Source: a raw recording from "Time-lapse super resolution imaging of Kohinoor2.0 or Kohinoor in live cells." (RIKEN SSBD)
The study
The authors image live COS7 cells (African green monkey kidney line) expressing the photoswitchable green fluorescent protein Kohinoor or its engineered variant Kohinoor2.0, using SPoD-OnSPAN super-resolution microscopy (polarization-modulated 488 nm excitation and on-switching, 405 nm off-switching, about 1 W/cm2).

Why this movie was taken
It is one of eight short actin series comparing the two proteins, four cells each, chosen for similar mCherry expression. This cell expresses mCherry-P2A-LifeAct-Kohinoor2.0. Greyscale is reconstructed LifeAct-Kohinoor2.0 fluorescence on actin filaments; mCherry is not shown. No drug or stimulus is recorded. Single panel, 10.2 µm field (part of a cell), 0.02 µm per pixel, no scale bar or clock. Each image is computed from 18 exposures taken in 6 s. The cell was imaged every 3 min, but only selected time points were kept; the 5 frames shown are inferred, not stated, to be at 0, 1, 2, 3 and 4 h. Single filaments cannot be reliably followed across these gaps. Contrast is fixed (gamma 0.55) and shared by all eight cells, with no bleach or drift correction added, so brightness changes can reflect bleaching or focus as well as actin.

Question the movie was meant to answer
How do the LifeAct-Kohinoor2.0 signal and the actin pattern it shows compare between time points during repeated super-resolution imaging?

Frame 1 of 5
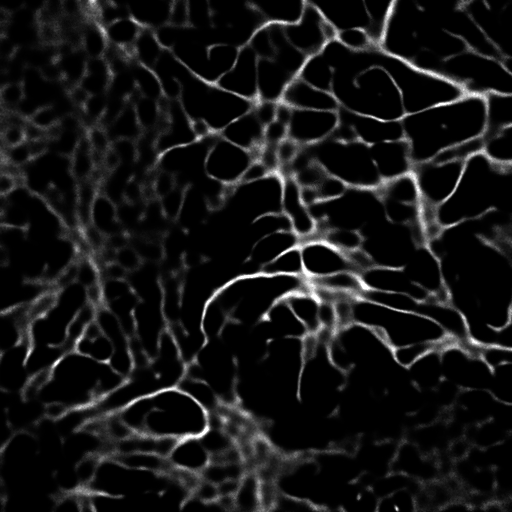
This part of a COS7 cell holds a branched, interconnected actin network, most likely cortical actin close to the coverslip, although the frame shows no cell edge to place it. In such cells, Arp2/3 and formins build filaments, crosslinkers and myosin II bundle and tension them, and cofilin helps dismantle them, so filaments typically renew within seconds to minutes. LifeAct binds F-actin weakly and reversibly, so the reporter should keep redistributing as the network remodels. The P2A sequence lets the cell make mCherry as a separate protein. The experiment asks whether Kohinoor2.0, switched on and off at each imaging round, still reports actin after hours.

At the start, LifeAct-Kohinoor2.0 labels the network strongly. Thick strands, probably bundles of many filaments, meet at bright junctions and enclose openings from a few hundred nanometres to over a micrometre wide. In the close-up, strands fan out from one such hub; some curve, and others end freely or leave the focal plane. A finer, dimmer mesh fills the region to the left, perhaps thinner cortex or actin at another height. The dark gaps hold little detectable LifeAct signal, but the reconstruction may suppress sparse filaments, so they need not be free of actin.

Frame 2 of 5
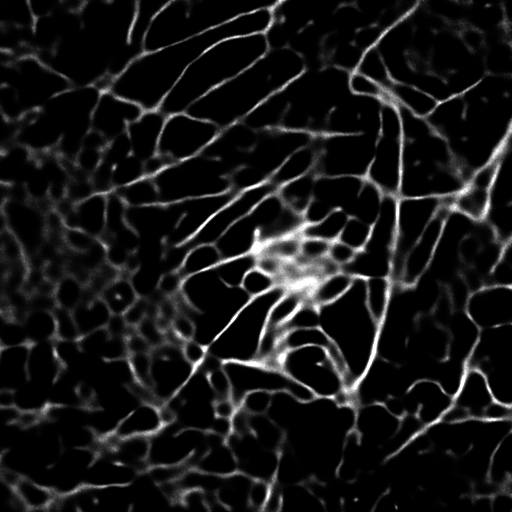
The actin network has been rearranged almost completely over this interval of probably an hour: few strands can be matched with the first frame, as expected if filaments turned over many times. Cell movement or drift could also have brought a different piece of cortex into view.

Near the earlier hub, LifeAct-Kohinoor2.0 now marks a dense actin patch, perforated by small rounded openings, with strands radiating from it. Myosin II may have pulled filaments together into this aster-like cluster, or local Arp2/3 assembly may have built it. The gap hides which, and whether it descends from the old hub. Beyond it, long, roughly parallel strands and one long bundle beside the patch suggest tension aligning actin, though without a myosin marker this is a guess. The finer mesh to the left persists in character, not strand by strand.

The reporter still resolves thin strands with no obvious overall dimming, so enough switchable Kohinoor2.0 remains to follow the network.

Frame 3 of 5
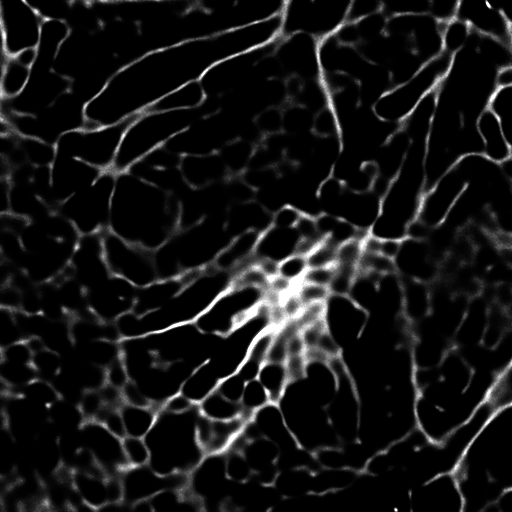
The cell again has a dense actin patch in nearly the same place, although most strands around it have been replaced. This makes a wholly different piece of cortex less likely than frame 2 suggested, but a new patch could have formed there between the sampled times. If it is the same patch, the structure outlasts its filaments: actin probably keeps assembling and being gathered there as older filaments are dismantled.

The patch is now broader and brighter, a perforated sheet that splays into bundles, mostly along one diagonal. Myosin II pull on crosslinked filaments could produce this radiating form, but pull is not required: in living HeLa cells, similar actin stars and asters depended on Arp2/3 nucleation and not on myosin II [PMC5316839]. Neither is labelled here, and better focus could add to the brightness. The long bundle beside the earlier patch is no longer recognisable, and elongated loops replace many of the parallel strands.

LifeAct-Kohinoor2.0 still resolves both the patch and thin strands, so bleaching has not visibly eroded the network's readout.

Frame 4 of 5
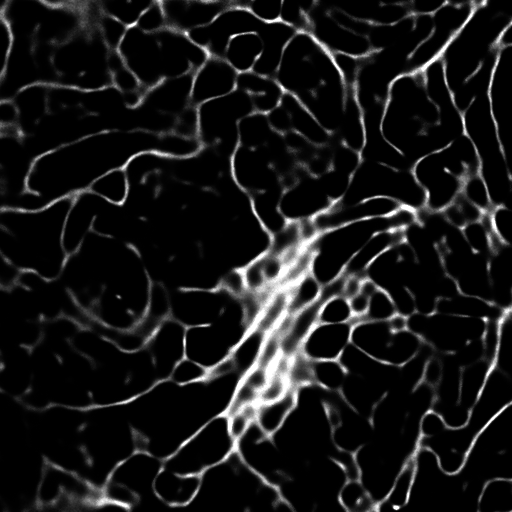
The cell has built up more actin in the dense patch and extended it into an elongated band about 4-5 µm long, with near-parallel strands and slit-like openings replacing much of the earlier radiating sheet. The patch's total signal is about a third higher than before, mostly because actin now fills the band's far end, so this is net accumulation and not only rearrangement. The strands keep to within about ten degrees of the earlier splay, but the band as a whole stands somewhat steeper. Tension may have drawn crosslinked filaments into line, with myosin II a plausible source of pull, though alignment alone would not add actin. Formins adding new filaments along existing bundles could give both, and the gap cannot separate the two. A dense structure here for a third sampled time favours one persistent site of actin accumulation, though repeated reassembly remains possible.

Around the band the cell has again replaced most strands, with rounded meshes now bordering one flank. The fine mesh to the left has largely given way to wider openings, through remodelling or a shift in focus.

LifeAct-Kohinoor2.0 gives its strongest signal so far and still resolves thin strands, arguing against severe loss of usable reporter; better focus could contribute to the gain.

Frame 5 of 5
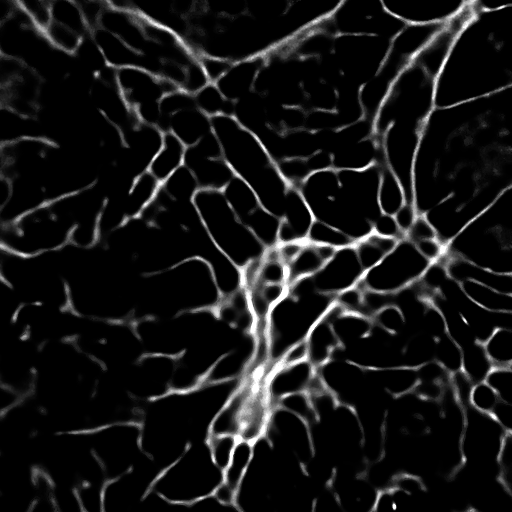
The dense actin band has largely come apart, and LifeAct signal within its former outline has fallen by about a third. One half is now a few separate bundles around wide openings, while a compact, bright cluster remains at the far end, still linked by strands to junctions on the right. Actin loss there has probably outpaced assembly and gathering, through cofilin-driven disassembly or weaker crosslinking. Tension may also have pulled filaments into fewer bundles, but coalescence alone should keep their total signal inside the band, so some actin was probably lost or moved out. A focus change could contribute. The remnant lies where the band was, supporting a long-lived but changeable site of actin accumulation.

Elsewhere the cell has again replaced most strands. Thick bundles now converge on hubs to the right, whereas many strands on the left are short and disconnected, through remodelling, defocus or signal too weak to reconstruct.

LifeAct-Kohinoor2.0 is dimmer in the former band, but bundles elsewhere stay as bright as before, and the field as a whole is still about 30% brighter than in the first frame. Bleaching alone is therefore unlikely to explain the loss. Across the sampled times, the reporter still resolves actin strands while their pattern changes extensively; modest bleaching cannot be excluded.

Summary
The cortex of a COS7 cell is continually rebuilt: Arp2/3 and formins assemble filaments, crosslinkers and myosin II gather and tension them, and cofilin helps dismantle them. LifeAct-Kohinoor2.0 binds F-actin reversibly, so it redistributes as the network changes. Only actin is labelled here, so the roles of these proteins come from other work. LifeAct competes with cofilin and myosin for F-actin [PMC7717565], so the probe itself could alter turnover.

At the start (0 h), the cell shows a branched network with a hub of fanning strands and a finer mesh to the left. By the second time point (inferred 1 h), most strands have been replaced and a dense, perforated patch lies near the earlier hub. At about 2 h it is broader and brighter, splaying into bundles. At about 3 h it has gained about a third more signal and become an elongated band of near-parallel strands. By about 4 h the band has partly separated into bundles, leaving a compact cluster at one end, and signal in its outline has dropped by about a third. The surrounding strands change between all sampled times. The site of accumulation therefore seems to outlast its filaments, although repeated reassembly is possible.

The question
The movie answers this partly. LifeAct-Kohinoor2.0 resolves thin strands and bundles in all five frames, so usable reporter remains to the last sampled time. Signal does not fall steadily: relative to frame 1, mean displayed signal is about 1.2, 1.2, 1.5 and 1.3 in frames 2 to 5. The central actin gives most signal in frame 4 and returns in frame 5 to roughly its frame 3 level, while bundles elsewhere stay bright. The actin pattern differs extensively between every pair of frames, with a dense central structure recurring in frames 2 to 5.

Bleaching cannot be measured here, because actin redistribution, focus and reconstruction also change brightness and no mCherry reference is shown. Short or disconnected strands in frame 5 could reflect weaker signal. This cell alone cannot show an advantage over Kohinoor. In the companion series, the other three Kohinoor2.0 cells ended at about 0.6, 0.7 and 1.2 times their starting mean, whereas two Kohinoor cells ended at about 0.1, which fits better signal retention by Kohinoor2.0 in a small sample.

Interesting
1. Dense actin recurs near one place in frames 2 to 5. A lasting adhesion, membrane site or myosin cluster could keep recruiting filaments. In HeLa cells, radiating actin stars and asters depend on Arp2/3 and not on myosin II [PMC5316839], so sustained nucleation is another candidate. Confidence is moderate for recurrence, low for continuity or cause. Imaging every few seconds with labelled paxillin, Arp2/3 and myosin II, then inhibiting Arp2/3 with CK-666 or myosin with blebbistatin, would test this.

2. The patch becomes a band (frames 2 to 4) and then fewer bundles (frame 5). Tension could align and coalesce filaments, perhaps as an early step toward stress fibres; in other cells, myosin II pulses turn cortical meshwork into thin cortical stress fibres with a typical half-life near 25 min [PMC7877910]. The gain in signal up to frame 4 suggests added actin as well as alignment. The shape change is clear; the mechanism is a guess. Laser cutting would reveal tension through recoil, and formin or myosin inhibition would help separate growth from pulling.

3. Small rounded openings, often about 0.3 to 0.6 µm wide, perforate or border the dense actin. They could surround membrane invaginations or vesicles, or be simple mesh pores. Confidence is low, because reconstruction can turn dense, blurred signal into a mesh. Phalloidin imaging by another super-resolution method or platinum-replica electron microscopy of the same cell would check them; clathrin or caveolin labels would test the membrane idea.

